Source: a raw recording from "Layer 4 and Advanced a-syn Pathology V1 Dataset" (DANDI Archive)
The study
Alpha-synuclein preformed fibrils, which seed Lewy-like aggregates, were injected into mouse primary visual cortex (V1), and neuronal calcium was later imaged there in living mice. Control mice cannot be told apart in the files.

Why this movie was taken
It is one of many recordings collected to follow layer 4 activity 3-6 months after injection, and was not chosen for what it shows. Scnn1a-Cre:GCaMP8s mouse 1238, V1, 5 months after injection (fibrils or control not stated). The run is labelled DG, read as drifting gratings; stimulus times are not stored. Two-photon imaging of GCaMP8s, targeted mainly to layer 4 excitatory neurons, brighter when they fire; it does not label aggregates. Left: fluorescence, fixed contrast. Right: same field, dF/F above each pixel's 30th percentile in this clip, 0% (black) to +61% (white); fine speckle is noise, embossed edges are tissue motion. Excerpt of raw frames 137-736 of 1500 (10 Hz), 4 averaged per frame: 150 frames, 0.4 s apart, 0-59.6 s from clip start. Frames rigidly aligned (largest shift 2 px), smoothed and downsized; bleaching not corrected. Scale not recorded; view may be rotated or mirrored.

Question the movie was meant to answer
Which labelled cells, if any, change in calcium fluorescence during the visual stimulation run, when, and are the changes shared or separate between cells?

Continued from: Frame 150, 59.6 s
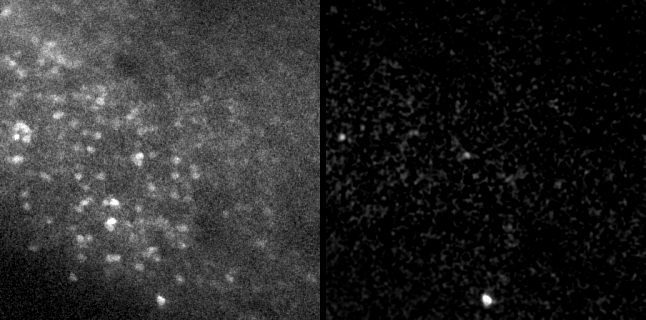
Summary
Layer 4 excitatory neurons receive thalamic visual input and pass it to other layers. Their spikes admit calcium, which brightens GCaMP8s; the signal fades once firing stops and calcium is cleared. Here a few somata at a time were active while most stayed near baseline. The original pair was raised at 0 s, one of its lobes surged at 2.8 s, and a thin-region soma stayed active to beyond 5 s. New neurons took over at 10.8–12.0 s, one of them staying active to about 16 s. The largest co-active set built from 16.0 to 18.8 s, then broke up cell by cell, leaving a midway soma strongly raised to about 24 s. Later activity centred on the dark-corner margin (26.4–30.4 s), one lobe of the pair (30.8 and 35.6 s), one soma between the crowded and thin regions (39.6 s), a group in a hazier edge cluster that started together at 43.6 s and lasted to 46.8 s, and the margin again (50.4 s). An isolated soma on that margin dominated at 59.6 s. Diffuse signal repeatedly rose and fell by about a tenth; quiet cell bodies followed it in proportion, so it is mostly an overall brightness change.

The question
Partly answered. Many labelled somata clearly change, mostly in staggered, partly overlapping sets. The firmest cases rise or persist while the background falls: the set at 16.8–18.8 s, the midway soma at 20.8–22.8 s, the region-border soma at 39.6 s and the margin soma at 58.0–59.6 s. Sharing is clearest at 18.0–18.8 s, when about ten of 89 cell-sized sources were more than 30% above baseline at once; independently shifted traces usually peak at seven or eight and reach ten in only a few percent of trials, so this is suggestive of common drive, not proof. The most nearly simultaneous onset is at 43.6 s, in a handful of cells. Field-wide haze and the joint dips at 20.0, 28.0, 52.0 and 55.6 s are shared but probably not neural. Without stimulus times, visual driving cannot be judged, nor can any fibril effect.

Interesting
First, both two-lobed sources behave as touching neurons. The original pair had one lobe active alone at 5.2 and 18.0 s and the other alone at 30.8, 35.6 and 48.0 s; the dark-corner source had one alone at 6.4 s, the other at 13.2 and 43.2 s, and both at 26.4 s. They probably share some input but differ in tuning. Fairly confident that they are separate cells; higher-magnification stacks and separate traces aligned to grating direction would test the tuning.

Second, some neurons returned in separate episodes, including the pair's two cells, the soma between the dark-corner margin and thin region (18.0, 27.2, 34.8, 38.0, 53.6 and 57.2 s) and the isolated margin soma (30.4, 50.4 and 59.6 s). This could reflect repeated preferred gratings or spontaneous ensembles. Recurrence is fairly secure, its cause is not; compare stimulus-aligned trials with grey-screen recordings.

Third, diffuse signal often faded while somata stayed raised, notably at 12.0, 18.8 and 54.8 s. Shared input to neuropil would raise the haze without making quiet somata brighter in proportion, yet they brightened and dimmed with it; similar field-wide changes also occur in a spontaneous-activity run from another mouse. Laser or detector drift, blood absorption or a focal change could each cause it. Only regional differences of a few percent, as at 21.6–22.4 and 43.6–46.4 s, leave room for local input. A calcium-insensitive red marker would separate these causes, with running and pupil size recorded alongside.

